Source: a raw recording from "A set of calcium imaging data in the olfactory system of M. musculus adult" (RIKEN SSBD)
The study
In vivo two-photon GCaMP imaging of the adult mouse olfactory system (sensory neuron cell bodies, their axon terminals in glomeruli, and mitral/tufted cells), comparing activity during different kinds of nasal airflow and during odors at several dilutions.

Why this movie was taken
It is one trial of a series with benzaldehyde or valeraldehyde under periodic or continuous airflow. From its label, this trial is benzaldehyde 1:100 with continuous airflow instead of sniff pulses; the odor itself may be pulsed. Mitral/tufted cells are imaged, inferred to be their dendrites in glomeruli; GCaMP variant not recorded. Both panels show the same 509 x 24 µm strip. Top: fluorescence in gray, lightly smoothed. Bottom: dF/F against the mean of 47-52 s, blurred by 4 µm: black no change, red +30%, yellow +80%, white +150% or more, blue -25%, cyan -50%. 207 frames, 0.106 s apart, each the mean of 3 scans, cover 47.0-68.8 s of a 76 s recording. Odor onset is not recorded; about 54 s is inferred from other trials. No motion or bleaching correction, so drift or bleaching can mimic signal changes; detector offset is not subtracted. The trial was not chosen for its content and may be uneventful.

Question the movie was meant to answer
Does mitral/tufted cell fluorescence change around the odor period under continuous airflow, and if so where and when?

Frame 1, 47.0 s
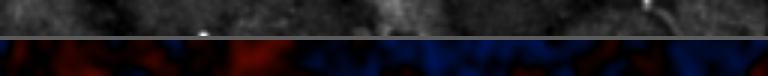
Mitral and tufted cells are the output neurons of the olfactory bulb. Each typically sends one primary dendrite into a single glomerulus, where its tuft receives glutamate from sensory axons that share one odorant receptor. Periglomerular and short-axon cells inhibit the tufts and the sensory terminals, so a glomerulus can be excited or suppressed. GCaMP reports calcium entering with spikes and synaptic input, lagging them by tenths of a second or more. Sniffing normally packages this input into bursts, partly because sensory neurons also respond to airflow itself; here steady flow removes that pulsing, and the trial asks whether benzaldehyde still shifts output activity.

Before the inferred odor onset, the tissue appears to be at a fluctuating rest. Resting fluorescence is uneven, with broad brighter patches, probably dendritic neuropil, separated by dim gaps that could be vessels or sparsely labelled tissue. A thin curved process near one end may be a dendrite, and the small intense spots could be cell bodies or debris. One patch tens of micrometres wide sits modestly above its own baseline mean while much of the neighbouring neuropil sits slightly below. This probably reflects ongoing spontaneous activity, or a response to the airflow, though slow drift or bleaching could contribute. It cannot be an odor response if the inferred timing holds.

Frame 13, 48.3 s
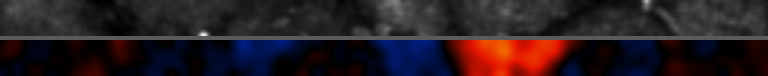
The dendrites in one probable glomerulus have just fired a synchronous calcium burst. A dim neuropil patch about 80 µm wide, beside the brightest central patch, stays about 5% below its mean until 48.1 s, then rises within 0.2 s to about +35% on average and roughly +50% at its core. The rise fills the patch and stops near its borders, while its neighbours stay flat or dip slightly and the bright spots and curved process hold position, so tissue movement is an unlikely cause. The patch's earlier deficit probably reflects a baseline window that includes this burst.

In bulb slices, external tufted cell bursting, gap junctions and glutamate spillover synchronise the cells of one glomerulus; something similar probably acts here. The burst precedes the inferred odor onset, so it is probably spontaneous or driven by airflow or breathing.

The patch active at 47.0 s strengthened, faded, dipped and rose again within about a second, which is too fast for the slow drift or bleaching I allowed for.

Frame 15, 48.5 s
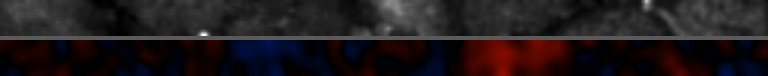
The glomerulus that burst is already shutting off. Its dendrites probably stopped firing within about 0.1 s of the peak, and pumps and exchangers are now clearing their calcium. The signal falls almost together across the patch, from about +35% on average to +22% at 48.4 s and +12% at 48.5 s, still well above its resting level near -5%. Measured from that rest, it has lost just over half in 0.2 s, which is quick for GCaMP, so the burst was probably brief, not a sustained discharge.

The activity did not spread as it faded, which supports coupling within one glomerulus rather than a travelling wave. The bright neighbouring patch, about 8% below its mean at the peak, is back at its mean by 48.5 s. Lateral inhibition by short-axon cells could produce such a dip, but the patch was already sliding before the burst began, so its own rhythm explains it as well.

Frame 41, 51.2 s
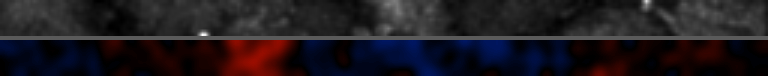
The glomeruli keep taking turns, each rising on its own schedule before the inferred odor onset. By 48.8 s the glomerulus that burst is back about 4% below its mean, where it stays through 51.2 s. Since its baseline window includes the burst, this is probably rest rather than inhibition.

Meanwhile the bright central patch reaches about +12% at 48.7-48.9 s, settles, rises weakly at 50.8 s and dips by 51.2 s. Beyond it lies a region about 75-80 µm wide whose two halves act separately. The nearer half flickers up to roughly +20% at 49.1 s and +15% at 49.6 s. The farther half, a patch about 45 µm wide, dips about 10% at 48.8-48.9 s, hovers near its mean, dips again by 51.0 s and then jumps to about +15% within 0.2 s. Each signal fills its own patch while the bright spots hold still, favouring synchronous dendritic calcium entry over movement.

Tufts within a glomerulus probably share excitation while different glomeruli remain loosely coupled. The central dip during the last rise could reflect lateral inhibition, but its own rhythm would suffice.

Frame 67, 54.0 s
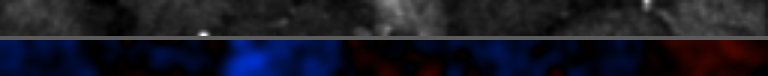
The glomeruli keep alternating up to the inferred odor onset, and no clear benzaldehyde response has appeared. The 45 µm patch drops from its peak to near its mean by 51.7 s. The dim glomerulus that burst at 48.3 s fires again, its tufts going from just below their mean to about +20% within 0.1 s at 51.5 s, with a smaller second crest at 51.9 s and rest again by 52.3 s. The bright central patch sinks to about -12% at that second crest, then swings to +8% at 52.2 s and flickers between -5 and +7% until 53.6 s. Its dip again accompanies a neighbour's burst, as at 48.3 s, which lateral inhibition could explain, though two coincidences are weak evidence. Because activity skips over the centre and returns to it, a travelling wave is unlikely; separately timed tuft bursts fit better.

The end glomerulus beyond the curved process shows only small flickers, up to about +7%, from 52.9 to 54.0 s.

At 54.0 s the 45 µm patch dips to about -13%, only slightly deeper than the dips near 52.8 and 53.4 s. These repeated brief dips look like pauses in ongoing firing rather than the start of odor-evoked suppression.

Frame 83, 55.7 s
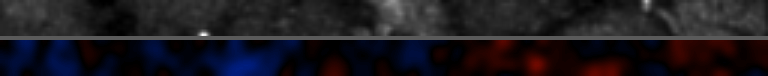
The dim glomerulus beside the bright central patch has burst a third time, in the same territory as at 48.3 and 51.5 s and again after a gap of about 3.3 s. Its tufts sit slightly below their mean through 54.6 s, reach about +20% together by 54.8 s, with a brighter core, and are nearly back at their mean by 55.1 s. The burst follows the inferred odor onset, but two like it came before, so its own recurrent bursting explains it as well as benzaldehyde. The central patch, up about +10% at 54.3 s, stays at its mean during this burst, so the dip that accompanied the earlier two is not obligatory.

The dip at 54.0 s is over by 54.2 s, arguing against sustained suppression. The two halves of the 80 µm region again rise at different times: the farther half to about +10% at 55.0 s, the nearer half to about +18% at 55.3 s.

The end glomerulus sits near +7-10% from 54.6 to 55.3 s and eases back to about +3%, a small reversible rise that slow drift would not explain.

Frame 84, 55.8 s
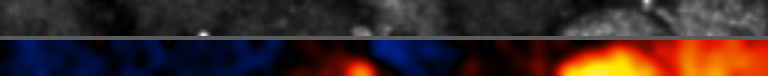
Two glomeruli flanking the curved process have switched on together, the strongest and widest activation so far and the first good candidate for a benzaldehyde response. Within 0.1 s, tufts of the dome-shaped glomerulus nearer the centre go from near their mean to about +75% and higher in the core, and the end glomerulus from near its mean to about +45-60%. The dome's rounded border now stands out in raw fluorescence while the intense spots hold still, so calcium entry explains this better than movement. Beside the bright central patch, a discrete oval about 13 µm across, faintly visible before, brightens in the same step by roughly +50%. Its size and shape suggest the cell body of a tufted cell or another labelled neuron near a glomerulus.

Shared timing in separate glomeruli suggests common sensory input, probably odor reaching several receptor types, with delivery delay or an inexact inferred onset explaining the lag. A coincident spontaneous burst remains possible; persistence would argue against it.

The dim glomerulus that burst earlier stays near its mean, so recruitment is selective so far. Weak dips elsewhere are within the usual fluctuation, giving little evidence for lateral inhibition.

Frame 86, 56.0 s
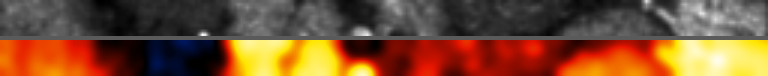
Output activity has spread from local bursts to a strip-wide response, strengthening the case for benzaldehyde input. The 80 µm region that dipped at 54.0 s climbs from near its mean to about +30% at 55.9 s and +95-110% at 56.0 s, peaking in two lobes that support my two-glomerulus reading. The end glomerulus passes +100%, and the glomerulus at the opposite end rises to about +45%, almost all in the last 0.1 s. Raw fluorescence brightens in each while landmarks hold position, so movement is unlikely.

The dome was among the first to activate, but is already down to about +50%. A brief pulse of sensory input, or feedback inhibition, could end its firing so soon. Staggered onsets probably reflect differing receptor sensitivities. The central patch and dim glomerulus reach only about +20%, so a uniform travelling wave fits poorly, and a patch near the far end stays slightly below its mean.

The probable cell body doubles its signal as a discrete oval with near-baseline tissue beside it, in step with the end glomerulus.

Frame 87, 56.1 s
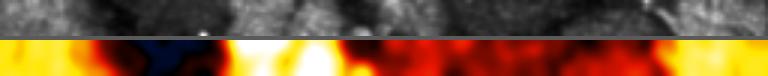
The response is now passing from early glomeruli to late ones. The dome's tufts, among the first to fire, have fallen from about +50% to +20-25%, so most of their calcium rise has gone within about 0.3 s of its peak. The 80 µm region climbs to about +120% or more, with both lobes reaching +150% in places, and the glomerulus at the opposite end doubles to roughly +80%. The end glomerulus and the probable cell body have passed their peaks, easing to about +80-90% and +75%.

Opposite trends within 0.1 s rule out a shared brightness change or simple movement. Glomeruli probably differ in receptor sensitivity and in how quickly periglomerular inhibition cuts off their output, though sensory input was not imaged. The dome's brevity fails my persistence test, so a coordinated spontaneous burst remains possible.

Between the two rising regions, a patch about 50 µm wide stays slightly below its mean. It may be unresponsive or laterally inhibited, but the dip is too shallow to decide.

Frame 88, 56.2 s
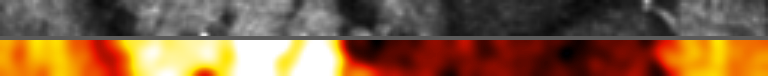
The silent patch between the two active regions has now joined the response, so it was late rather than unresponsive. Its tufts go from slightly below their mean to about +125% within 0.1 s, almost together across some 65 µm, and the raw neuropil brightens up to a dim gap on its outer side. Such an abrupt, filled onset suggests a regenerative event: in bulb slices, exciting even one external tufted cell can occasionally trigger a long-lasting depolarization of the whole glomerulus [PMC8664379]. Weaker or later sensory input, or release from inhibition, could explain its roughly 0.4 s lag behind the dome.

The adjacent 80 µm region stays near +150%, while the glomeruli at both ends ease to about +65% and the dome to +10-15%. The sequence of early and late glomeruli therefore continues.

The probable cell body falls too, to about +45%, in step with the end glomerulus. The landmarks beside the curved process hold still, so its drop is a fall in calcium rather than a tissue shift.

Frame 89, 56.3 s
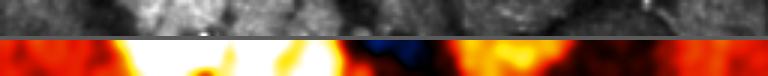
The dim glomerulus beside the bright central patch has now joined the population event. Its tufts go from about +13% to +75% within 0.1 s, almost together across their familiar territory, and the raw neuropil brightens too. This exceeds its bursts at 48.3, 51.5 and 54.8 s, and it comes only about 1.5 s after the last one, where earlier gaps were about 3.3 s. Shared drive, probably from odor, may have triggered its bursting mechanism early, though irregular spontaneous firing remains possible. It joins about 0.5 s after the dome, the latest of the glomeruli so far.

The bright central patch next to it drops from about +15% to its mean, and below it in places. It also dipped around the bursts at 48.3 and 51.5 s, but not at 54.8 s, so lateral inhibition from this neighbour is possible rather than established.

The 65 µm late patch now reaches about +150%, level with the 80 µm region, while both end glomeruli fall to around +30% and the dome nears baseline.

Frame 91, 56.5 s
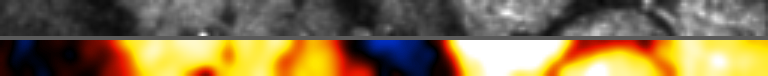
The dome and end glomeruli have fired a second time, so the response is now repeating rather than simply passing from early to late glomeruli. The dome's tufts go from near baseline at 56.3 s to about +60% at 56.4 s and +120% at 56.5 s. The end glomerulus rises alongside, from +35% to about +115%, and the raw neuropil of both brightens while landmarks hold still. This is about 0.6 s after their first joint peak, so the dome's early fall was the gap between two beats rather than failed persistence. Recurring sensory drive, such as pulsed odor or residual breathing, or rebound from feedback inhibition could pace them.

The dim glomerulus has reached about +150%, well beyond its earlier bursts. The late patch and 80 µm region ease to about +70-115%, and the opposite-end glomerulus, which peaked at 56.1 s, is back at baseline; whether it will also repeat cannot yet be told. The central patch slips to about -7% on average and -15 to -18% at its core as its neighbour surges, which lateral inhibition would explain but does not prove.

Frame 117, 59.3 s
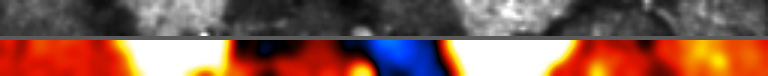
The population has settled into a regular rhythm: dome, both end glomeruli, late patch and the probable cell body each fire every 0.6 s, making one coordinated spontaneous burst unlikely and favouring benzaldehyde-driven input. Dome peaks at 57.1, 57.7, 58.3 and 58.9 s all reach about +125% and fall to +35-50% between beats. The opposite-end glomerulus reaches +60-75% about 0.2 s after each dome peak and returns to baseline, and the late patch saturates some 0.3-0.4 s after the dome, falling to +50-70%. Steady beats of equal size argue against adaptation in these glomeruli. Pulsed odor, residual breathing or circuit rebound could pace them.

The dim glomerulus beats as well, dipping to +90% at 56.8 s and +110% at 57.4 s; afterwards the display saturates, but raw fluorescence still halves between beats, on a rising floor. Calcium or firing therefore carries over between its beats. The 80 µm region instead falls to about +5-20% by 57.9 s and flickers weakly, suggesting adaptation or feedback inhibition.

The central patch sinks to an average of -15 to -20%, beyond -30% at its core. Each cycle it lifts by several percent and sinks again, so some of the rhythmic input still reaches it beneath a sustained suppression. Lateral inhibition or reduced sensory drive could hold it down.

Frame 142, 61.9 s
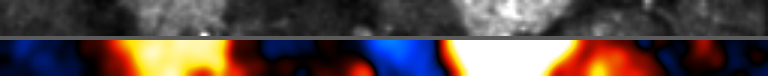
The odor-period rhythm has run like a clock and has now missed its first beat. Since 56.5 s the dome has peaked at +120-130% every 0.60 s, with no decline. In every cycle the end glomerulus follows it by about 0.1 s, the opposite end by 0.2 s, the late patch by 0.35 s and the dim glomerulus by about 0.5 s, the order of first recruitment. A common timed input reaching glomeruli with their own delays fits best. In the series' periodic-airflow trial this strip pulses at 0.6 s before any odor, but here it was quiet before the response, so pulsed odor is a likelier pacemaker than breathing or flow. Mitral and tufted cells are known to follow odor pulses much faster than this [PMC9145232].

The last full beats come at 61.3 s in the dome, 61.4-61.5 s at the two ends and 61.7 s in the late patch. At 61.9 s the dome, due again, manages only about +45%, and the end glomerulus has dropped straight through its usual floor of +35-40% to its mean. Because earlier beats did not weaken, loss of the pacing input, perhaps the end of odor pulses, fits better than adaptation. The dim glomerulus stays near or above +150%, so its activity can continue without that input.

The 80 µm region remains within about 10% of its mean. The central patch still rides its small cycle around -15%.

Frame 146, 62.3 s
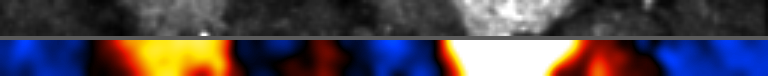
The shared rhythm has stopped, and the glomeruli separate by what they do without it. The opposite-end glomerulus and the end glomerulus, which always returned near their floors to fire again, instead slide below their pre-odor means, to about -15 to -18% by 62.2-62.3 s. The probable cell body falls to its mean and the dome to about +20%, neither with a new beat. Landmarks hold still and the fall is too fast for bleaching, so the tufts have probably lost both the rhythmic excitation and some of their ongoing activity; feedback inhibition built up during the response could add to this.

The late patch fires once more, to about +140% at 62.05 s, only 0.3 s after its last regular beat, then falls to about +80%. That extra crest is off the shared beat and has no counterpart in the early glomeruli, so it probably arises locally, from rebound or recurrent excitation.

The dim glomerulus stays saturated on the display, but its raw fluorescence crests at 61.8 s and again at 62.3 s, also off the old beat. It is therefore bursting on its own rather than holding a steady discharge. The central patch remains suppressed, easing from about -20% to -10 or -15%.

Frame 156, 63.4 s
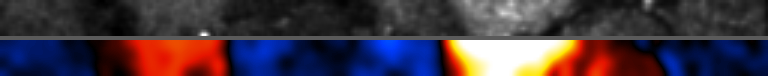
With the shared beat gone, most of the strip relaxes while one glomerulus keeps a rhythm of its own. This interval spans nearly two of the earlier 0.6 s cycles, yet the late patch shows no new beat: it falls from about +70% to +50% by 62.7 s, then drifts to about +35% by 63.4 s. Calcium is probably being cleared while residual firing slows the later decline.

The dim glomerulus ripples as it declines. Its raw fluorescence crests again at 62.8 and 63.3 s, at roughly 85% and 65% of the 62.3 s crest, and its flanks drop below +150% from 63.1 s around a still-saturated core. Crests about 0.5 s apart that no neighbour shares suggest its tufts are bursting intrinsically, as they did before the odor, but faster and from a high calcium level.

The far half of the 80 µm region sinks to about -11 to -15% by 62.6-62.8 s and stays low, while the near half dips only to about -5%; inhibition or lost ongoing activity could explain this. Both end glomeruli recover from about -15% to roughly -5 to -10% without firing, so their post-response trough is already lifting. The centre stays near -15%, and the dome near +15-20%.

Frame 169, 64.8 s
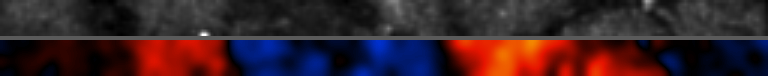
The dim glomerulus is losing the discharge that outlasted the rhythm. Its tufts average about +125% at 63.5 s, hold near +110% until 64.0 s, drop to about +70% by 64.2 s and reach about +40% by 64.8 s, with the raw neuropil dimming too. Small crests still come near 63.85 and 64.5 s, each lower than the last. Its 48.3 s burst lost over half its calcium signal in 0.2 s, so clearance alone should have been faster; these crests show that its tufts are still bursting, ever more weakly, as recurrent excitation or residual input runs down.

Central suppression averages about -15 to -20% through 63.9 s, then eases to about -10%, as its neighbour's signal falls. This fits fading lateral inhibition, though recovery of the patch's own sensory drive would look the same. Both end glomeruli return to their means, so recovery is now wider. Bleaching cannot produce these rises.

The late patch slips to about +25% and the dome holds near +20%, suggesting residual activity. The far half of the 80 µm region stays near -10 to -15%.

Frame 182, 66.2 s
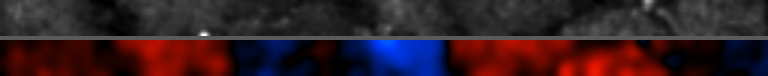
The dim glomerulus is nearing the end of its discharge, but its central neighbour is not recovering with it. The dim glomerulus's tufts crest once more at about +50-55% at 64.9-65.0 s, then sink to roughly +30% by 65.2 s and +16% by 66.2 s, with faint crests near 65.5 and 66.0 s. Weak residual bursting probably slows the decay.

The central patch, about -10% at 65.3-65.4 s, instead dips to about -20% at 66.1 s, and to -30% at its core, while its neighbour quiets. This brief dip breaks the inverse relationship, so lateral inhibition from that glomerulus alone no longer fits. Other inhibitory inputs or loss of the patch's own ongoing drive could explain it; bleaching would not readily reverse the earlier partial recovery.

The opposite-end glomerulus, which had sunk below its mean when the rhythm stopped, now overshoots to about +8-10% from 65.6 s, a slow rebound without beats. The two halves of the 80 µm region again fluctuate separately, the far half touching its mean only briefly at 65.3-65.4 s. The dome stays near +20% and the late patch near +15-20%, so their residual activity outlasts the rhythm.

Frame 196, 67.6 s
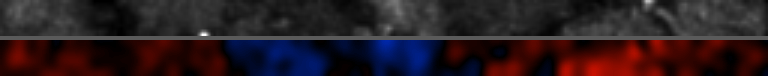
The bulb's output is settling back toward independent, low-amplitude fluctuations, with no shared beat. The dim glomerulus's tufts rise briefly to about +23% at 66.4-66.5 s, then fade unevenly to about +7% by 67.6 s, so their odor-period discharge is nearly over.

The central patch eases from its trough of about -20% to about -5% by 66.8-67.1 s, with a slight dip afterwards, so the deepening at 66.1-66.2 s was transient. Its recovery starts while the dim glomerulus is still rebounding, which again argues against inhibition from that neighbour alone. Bleaching could contribute to the small remaining deficit, but not to the recovery.

The opposite-end glomerulus reaches about +12-16% between 66.7 and 67.1 s and eases again. In the 80 µm region, the half nearer the centre slips from slightly above its mean to about -8% after 66.7 s, while the far half swings between about -3 and -14%; lost ongoing activity or local inhibition could explain both. The dome's steady +17-20% probably reflects residual calcium entry. Lateral drift is under about half a micrometre, and the same residue follows this odor in a companion trial but not valeraldehyde, so a chance focus shift is a weaker explanation.

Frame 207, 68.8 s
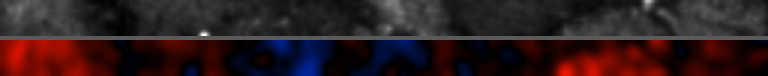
Most of the bulb's output has returned to locally timed fluctuations, but two glomeruli remain above their pre-odor level. In the 80 µm region, the far half falls from about -5% to -18% by 68.0-68.1 s, stays near -15% until 68.6 s, then jumps close to its mean at 68.8 s. Its tufts probably paused their ongoing firing and then resumed it together; inhibition may have caused the pause. Similar dips before the response suggest this needs no odor, and the abrupt recovery rules out bleaching. The nearer half recovers to about +3% at 68.4 s and dips partly again by 68.8 s.

The opposite-end glomerulus climbs from about +5% to +20% over a second without a beat. It has risen slowly since its trough at 62.2 s, so this looks more like a post-response rebound than a return to rest; the end glomerulus also lifts briefly, to about +12% at 68.5 s. The central deficit shrinks to a few percent and the dim glomerulus rests at its mean. The dome remains near +17%, probably from residual calcium entry. Overall, the strong response from 55.8 s has largely ended, with its likely odor origin still unconfirmed by a recorded onset.

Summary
Mitral and tufted cells carry the bulb's output. Their tufts receive sensory input within glomeruli, where local coupling synchronises them and interneurons restrain them. From 47.0 to 55.7 s, individual patches, probably glomeruli, rose and fell independently; the dim glomerulus burst briefly three times, at 48.3, 51.5 and 54.8 s.

At 55.8 s the dome, the end glomerulus and a probable cell body switched on within about 0.1 s. The 80 µm region and the opposite-end glomerulus followed by 56.0 s, the late patch at 56.2 s and the dim glomerulus at 56.3 s. The dome, both ends, the late patch and the dim glomerulus then repeated every 0.60 s, each at its own fixed delay and with little loss of size, until the last shared beat at 61.3-61.7 s. The 80 µm region quit within a second or two. The bright central patch rose briefly to about +20% at 56.1 s, then sank to an average of -15 to -20%, with a small 0.6 s ripple.

When the rhythm stopped, both end glomeruli slid to about -15 to -18% before recovering. The dim glomerulus alone kept bursting, about every 0.5 s and ever more weakly, for some 3 s. By 68.8 s most patches were near baseline, except the dome and the opposite end, near +20%.

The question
Yes: fluorescence changes strongly around the odor period, from 55.8 to about 61.8 s, with uneven decay afterwards. Increases reach +150% or more in the late patch and dim glomerulus and, at first, the 80 µm region; about +125-135% in the dome and end glomerulus; and +60-85% at the opposite end. The central patch is suppressed. Landmarks move less than about half a micrometre and neighbours change in opposite directions, so drift or bleaching is not the main cause.

Benzaldehyde is the likely cause. A second benzaldehyde trial under continuous airflow shows the same patches, order, rhythm and suppression, only about 1.1 s earlier at both start and stop. Two valeraldehyde trials in the same strip drive mainly the end glomerulus. Onset is still unrecorded and no odor-free trial was examined.

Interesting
1. Glomeruli repeat every 0.60 s, with fixed delays of up to about 0.5 s, although airflow is continuous. All four continuous-airflow trials show this rhythm during the odor period but not before it, whereas a periodic-airflow trial pulses at 0.6 s before odor too. Pulsed odor is therefore the likeliest pacemaker; the delays probably arise from sensory input and local circuitry. I am confident of the rhythm and fairly confident of its source. Record odor valve state and respiration, and image sensory terminals.

2. The central patch is suppressed while neighbours fire, yet still ripples with the beat, and it dips again at 66.1 s as the dim glomerulus quiets. Inhibition from that neighbour alone does not fit. Elsewhere, suppressed mitral/tufted calcium was nearly always accompanied by reduced glutamate input [PMC8059884], so weaker sensory drive is a serious alternative to lateral inhibition. The suppression is certain, its mechanism is not. Image glutamate and calcium together there, and silence short-axon or periglomerular cells.

3. Glomeruli differ sharply in how they hold a response. The 80 µm region adapts within one or two beats, the dome and end glomeruli follow every beat and stop with it, and the dim glomerulus goes on bursting near 0.5 s after the rhythm ends, as it does in the second benzaldehyde trial. It also bursts spontaneously, so an intrinsic tuft bursting mechanism is my guess. Record from its external tufted cells, and vary pulse rate and dilution.

